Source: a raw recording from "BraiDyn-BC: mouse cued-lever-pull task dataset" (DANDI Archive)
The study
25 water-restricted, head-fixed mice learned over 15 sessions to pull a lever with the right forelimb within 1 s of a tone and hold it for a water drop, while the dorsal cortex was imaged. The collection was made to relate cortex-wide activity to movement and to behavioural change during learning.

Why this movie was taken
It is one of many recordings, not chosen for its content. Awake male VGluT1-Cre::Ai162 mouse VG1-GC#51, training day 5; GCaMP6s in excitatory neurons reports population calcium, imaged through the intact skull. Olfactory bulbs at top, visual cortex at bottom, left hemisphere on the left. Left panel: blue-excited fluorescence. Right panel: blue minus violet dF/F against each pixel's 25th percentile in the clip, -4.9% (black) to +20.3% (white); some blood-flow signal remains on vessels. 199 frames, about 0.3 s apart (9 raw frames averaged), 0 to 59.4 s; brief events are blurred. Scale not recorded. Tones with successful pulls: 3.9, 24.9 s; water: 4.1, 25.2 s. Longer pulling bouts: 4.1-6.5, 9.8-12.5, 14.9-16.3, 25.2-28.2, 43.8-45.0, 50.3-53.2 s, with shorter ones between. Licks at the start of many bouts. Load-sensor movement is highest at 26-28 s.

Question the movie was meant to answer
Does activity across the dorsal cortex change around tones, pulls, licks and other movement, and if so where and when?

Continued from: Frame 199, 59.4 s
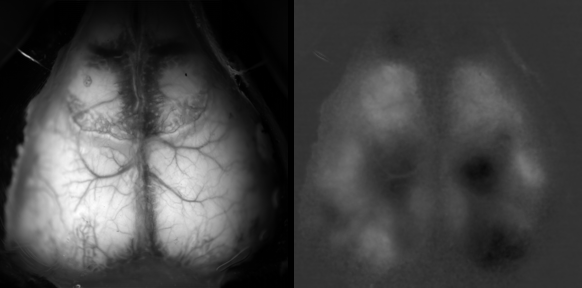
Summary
Excitatory neurons across the dorsal cortex work as several partly separate networks that rise and fall within 0.3–0.9 s. A frontal-lateral network, centred near the face/mouth premotor field (1.8 mm lateral, 2.5 mm anterior to bregma in PMC10255067; placed here by brain proportions) plus probable whisker cortex, takes part in most surges. Central patches, probably hindlimb and trunk cortex, often follow, and posterior, probably visual, cortex joins variably. Many sharp surges coincide with brief uncued pulls: 2.7, 36.9, 38.7, 40.5, 46.8 and 57.3 s. Others have no recorded pull or lick: frontal cortex at 1.2 and 14.1 s, and most cortex at 23.4 and 48.6 s. The central patches are strongest in bouts with licking and strong body movement (5–7, 25.5–28.5, 44.7–45.9 s) and usually weaker in pulls without licks. Cortex-wide activation can collapse during pulling (11.1, 52.8 s) or surge again within it (51.9 s). Arousal or facial-movement drive, combined with postural and visual inputs, probably produces these patterns; blood volume may deepen the lows.

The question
Yes for movement, unresolved for the tone. Nine of the fifteen sharpest frontal-lateral rises begin within 0.35 s of a recorded pull onset, where about three are expected by chance, and some rises come 0.7–0.8 s before a pull (14.1, 54.9 s). Central activity follows body movement closely (correlation 0.84 across 2 s bins, against 0.36 for frontal cortex); two later sessions of this mouse and one session of another show the same contrast. Its peak averages 11% in pulls with licks and 6% in pulls without, although the licked pulls are also mostly longer. At the first tone activity rises with a left lead (3.9–4.2 s), but pull and lick begin within the same frame. At the second tone activity is fading and no new response appears until the pull, when central cortex rises (25.5 s). Two rewarded trials, 0.3 s averaging and overlapping events cannot separate tone, pull, lick and reward. Bright midline sinus signal appears mainly with licking and is probably venous or mechanical.

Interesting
1. The central patches dissociate from the frontal-lateral network: they are relatively weak in small pulls with huge frontal surges (38.7, 40.5 s) and in a surge with almost no body movement (48.6 s), yet outlast frontal cortex after vigorous bouts (28.5, 45.9 s), sometimes more strongly on the right, ipsilateral to the pulling limb. They could carry bracing or limb feedback. I am confident of the dissociation, less of its cause. Body-part mapping, hindlimb video or EMG, and sensory block would test it.

2. Posterior cortex varies independently and can differ between hemispheres: strong on both sides at 36.9 s, but left active and right low at 59.4 s; it can also lead a surge (2.1, 23.1 s). Separate visual or arousal inputs are possible; moderately sure. Retinotopic mapping, pupil and eye tracking, and recordings in darkness would help.

3. Left olfactory bulb signal follows central activity by about 0.3 s (correlation 0.72) and so often remains as frontal cortex falls (28.5, 45.0, 52.5 s). Sniffing after movement could explain it; low confidence, because scattered light or blood signal could contribute. Respiration recording and a calcium-insensitive fluorophore control would test it.

